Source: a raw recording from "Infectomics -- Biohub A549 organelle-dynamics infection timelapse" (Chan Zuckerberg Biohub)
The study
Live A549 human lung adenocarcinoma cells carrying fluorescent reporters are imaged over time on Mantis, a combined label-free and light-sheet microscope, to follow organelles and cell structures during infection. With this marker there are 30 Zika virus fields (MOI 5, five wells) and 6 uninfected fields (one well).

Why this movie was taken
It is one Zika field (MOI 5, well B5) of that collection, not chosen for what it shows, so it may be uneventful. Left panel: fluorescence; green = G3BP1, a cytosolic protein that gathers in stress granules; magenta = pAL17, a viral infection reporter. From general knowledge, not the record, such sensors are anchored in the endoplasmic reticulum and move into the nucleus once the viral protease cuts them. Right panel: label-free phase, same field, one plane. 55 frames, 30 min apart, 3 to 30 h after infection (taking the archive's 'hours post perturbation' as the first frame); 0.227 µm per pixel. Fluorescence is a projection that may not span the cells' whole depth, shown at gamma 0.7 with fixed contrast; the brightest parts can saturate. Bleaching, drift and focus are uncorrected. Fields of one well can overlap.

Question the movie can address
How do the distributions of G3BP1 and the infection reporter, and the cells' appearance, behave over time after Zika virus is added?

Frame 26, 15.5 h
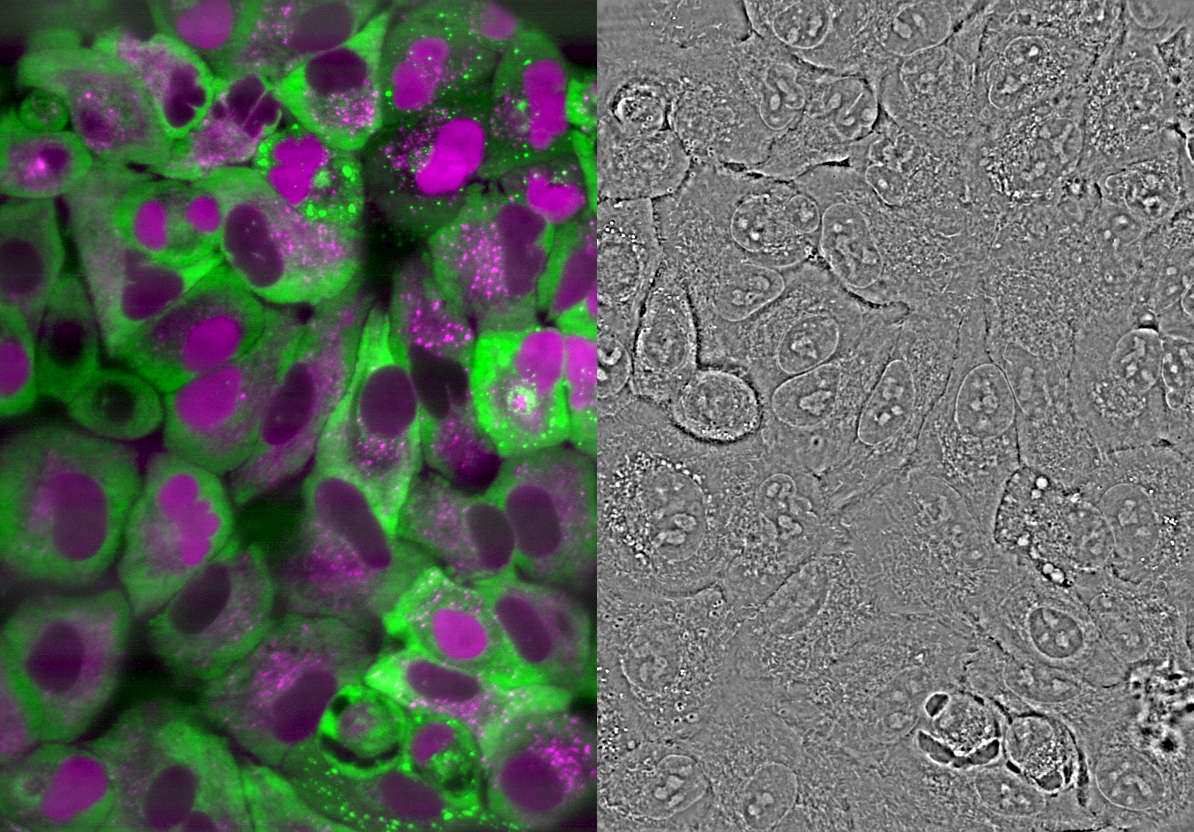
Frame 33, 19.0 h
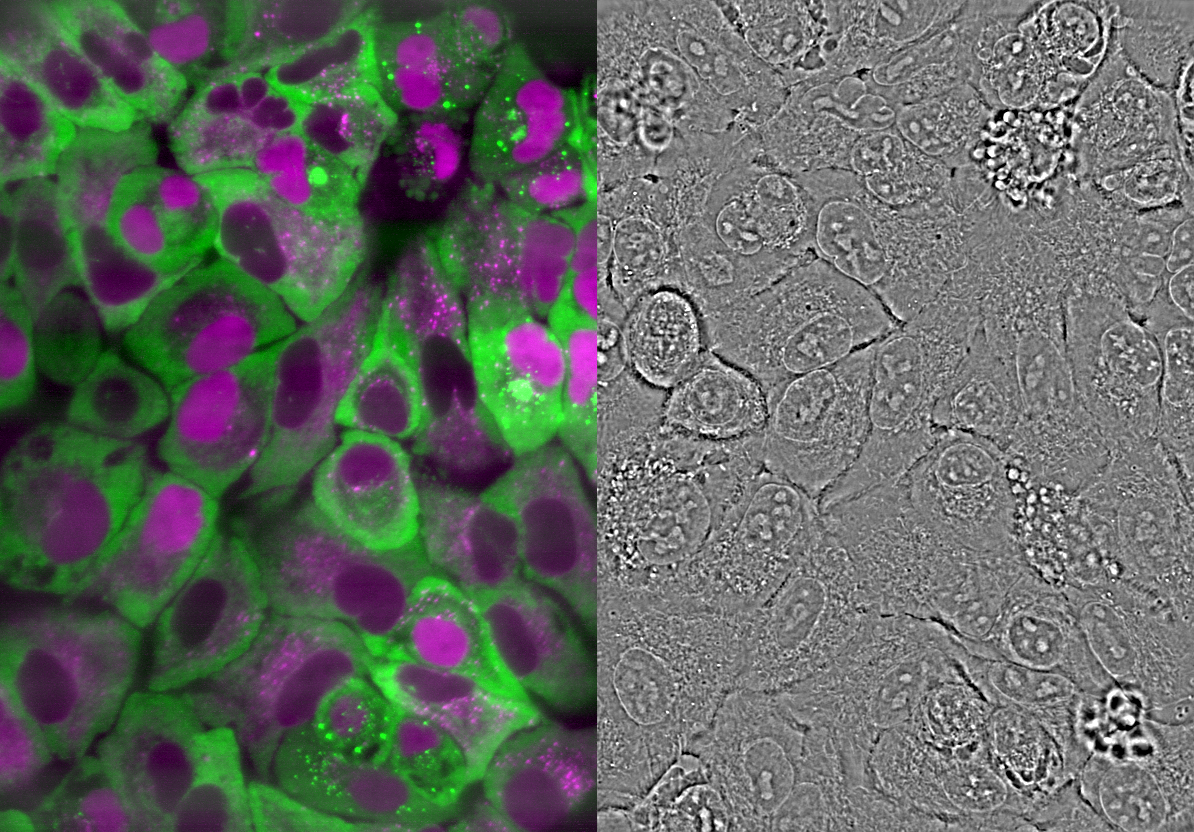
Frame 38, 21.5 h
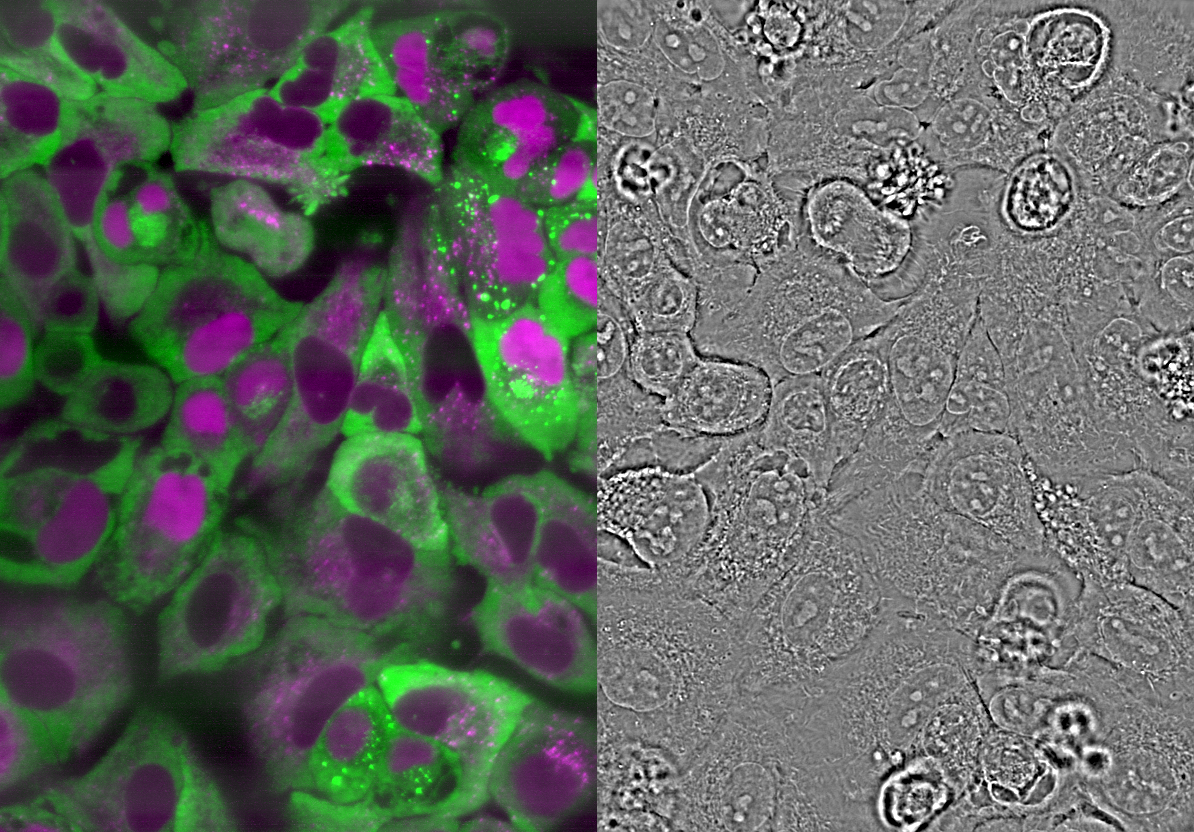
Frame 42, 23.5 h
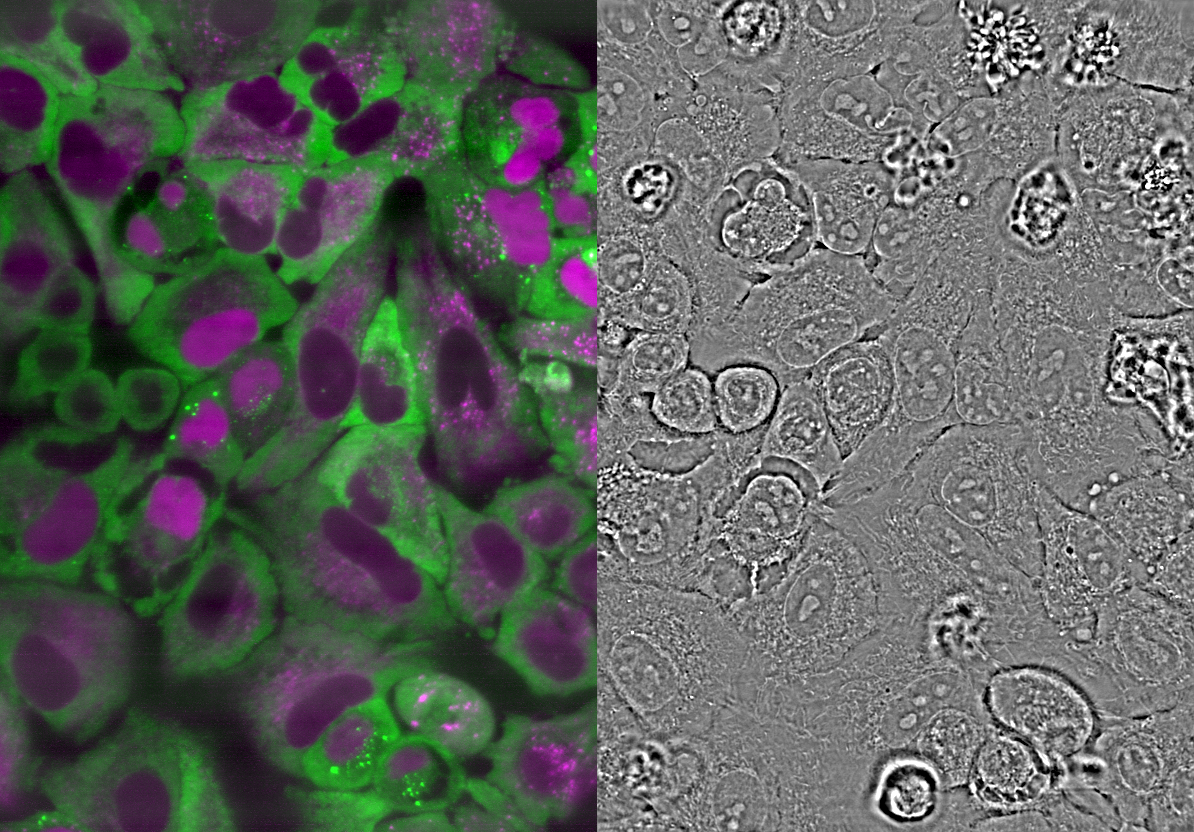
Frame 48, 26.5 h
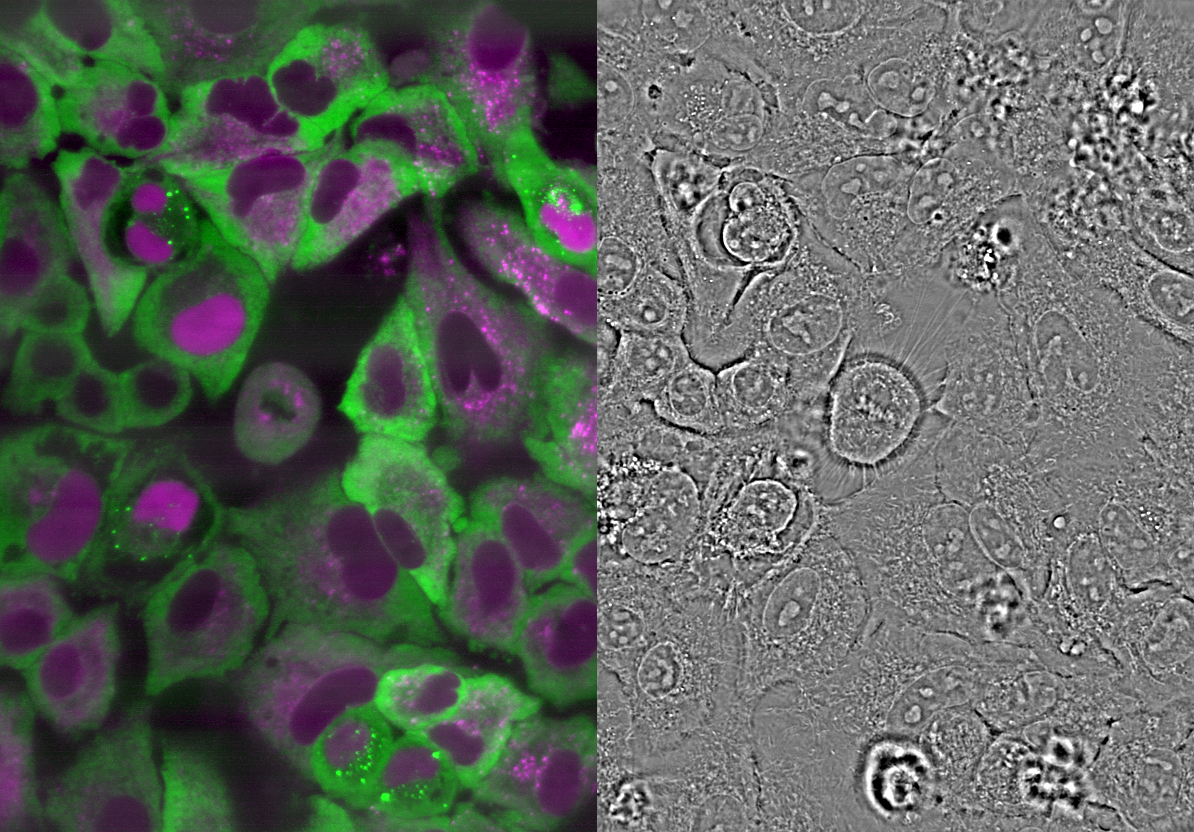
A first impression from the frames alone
Stress granules disperse before mitosis in a reporter-positive cell and return in both daughters after division. G3BP1 granules appear by 16.0 h, last through 17.5 h and are gone by 18.0 h. The nuclear boundary is lost at 19.5 h, the cell divides by 20.5 h, and both daughters hold granules by 22.0 h. The notes offer eIF2α dephosphorylation or viral disassembly as causes. The timing suggests a third, cell-cycle cause: mitotic kinases such as DYRK3 are known to dissolve condensates, and the stress drive may persist and rebuild granules in early G1. The link to the cell cycle is inferred from one lineage, and the granules disperse about 1.5 h before visible envelope breakdown.

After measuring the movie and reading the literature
Stress granules vanish, cell divides, granules return
In one Zika-infected cell stress granules vanished about 1.5 hours before it divided and came back in both daughters, but 12 of 13 similar abrupt losses seen in infected wells were not followed by division, so a link to division is not shown.

Stress granules are clusters of stalled messenger RNA and proteins such as G3BP1. The first reader saw them vanish before a reporter-positive cell divided and return in both daughters, and suggested a cell-cycle cause.

The tests that claim needs most, a cell-cycle marker and kinase inhibition, cannot be run here, and the count that can be made goes against it: of 13 curated abrupt losses in five Zika movies, only the target's preceded mitosis.

The sequence itself is real, in one lineage. Granules rise from 3 spots at 15.5 h to 29 at 16.0 h and 38 at 17.5 h, then fall to 11 and 3. Counts elsewhere hold at 238 and 236 over the step, and neighbouring cells keep their granules. The nuclear reporter is lost at 19.5 h, a metaphase plate is seen at 20.0 h and two cells at 20.5 h. Both daughters hold granules at 22.0 h and fragment by 25.0 h. The movie is a projection that may miss part of the cell's depth, so granules could in principle leave the imaged slab, but the cell was still flat and attached when they vanished, and only this cell lost them. A rise of diffuse G3BP1, expected on dissolution, was not seen in an untracked patch.

Granules also come and go without division. Of the 12 other losses, 8 cells were followed for 6 h and 4 for 2-4 h; none divided. In well C6 counts ran 22, 7, 23 in one cell and 18, 5, 15 in another, and a main-movie cell went 19, 4 and back to 19. These events were hand-picked, about four are in cells with little nuclear reporter, and only three closely match the target, so they show that mitosis is not required, not that it has no effect.

About 35 mitoses carried no clear granules, but only the target had obvious ones beforehand, so dissolution is barely tested. Granules in daughters are not special to this lineage: in all four other Zika movies, daughters of mothers without obvious granules gained them. The same detector found no loss or gain in one uninfected movie.

Best account, about 63%: ordinary granule cycling that happened to precede a division. A late-G2 dissolution remains possible, about 27%. The cycling mechanism is inferred: the nearest paper opened, PMC4996823, describes oscillating granules in hepatitis C infection, and PMC8097338 covers DYRK3. The record has no paper. What is left is a modest one: G3BP1 granules in cells of Zika-infected wells can appear and vanish between 30-minute frames.

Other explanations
1. Cell-cycle-timed dissolution in late G2 (DYRK3, CDK1 or similar), about 27%. For: order of events, complete loss, re-formation in both daughters; no clear discrete granules in about 35 mitoses inspected (23 strips in a check, the target, and about 11 more in the main movie). Against: only 1 of those 35 had obvious granules in the preceding 3 h, so the rest barely test dissolution; 12 of 13 losses lacked mitosis; loss came 1-2 h before envelope loss with nucleoli still visible. 2. Virus-driven disassembly, about 8%: not separable from eIF2alpha dephosphorylation; return of granules argues against a permanent block. 3. Focus, bleaching or projection artefact, about 2%: see observation details.

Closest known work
Nearest opened: PMC4996823 (review, passages), summarising Ruggieri 2012 (PMC3873964, not in the open collection). Same: repeated stress granule assembly/disassembly in cells infected by a Flaviviridae virus, with GADD34 countering eIF2alpha phosphorylation. Differs: HCV plus interferon in Huh7, not Zika in A549; mitosis not mentioned in the passage. PMC8097338 (opened, mitosis passages): DYRK3 promotes stress granule disassembly and dissolves other condensates such as SC35 speckles on mitotic entry, citing Wippich 2013 and Rai 2018 (not opened); no infection, no pre-mitotic stress granule case in those passages. PMC6613768 (opened, passages): about 10% of Zika-infected cells contain TIA-1 foci; fixed cells. PMC13497286: searches inside returned no match, content not assessed. Left as new: single-cell timing of G3BP1 granule loss and regain in Zika wells, and one lineage across a division.

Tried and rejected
A top-hat measure mixed granules with edges and was replaced by an isotropic-spot count. Raw detector losses (17-25 per Zika movie) include debris, death, drift and edges; 12 were kept by eye, so this is not a rate. A D5 loss (26>13) was left out as partial. Counts use fixed circles without tracking; single digits are background. Mitoses were found by eye, not exhaustively. The main-movie cell with granules only at frame 20 probably divides about 9.5 h later, too late to support a link; identity is inferred from position. Only one uninfected movie was opened. Literature searches for stress granules in mitotic cells gave no direct match.

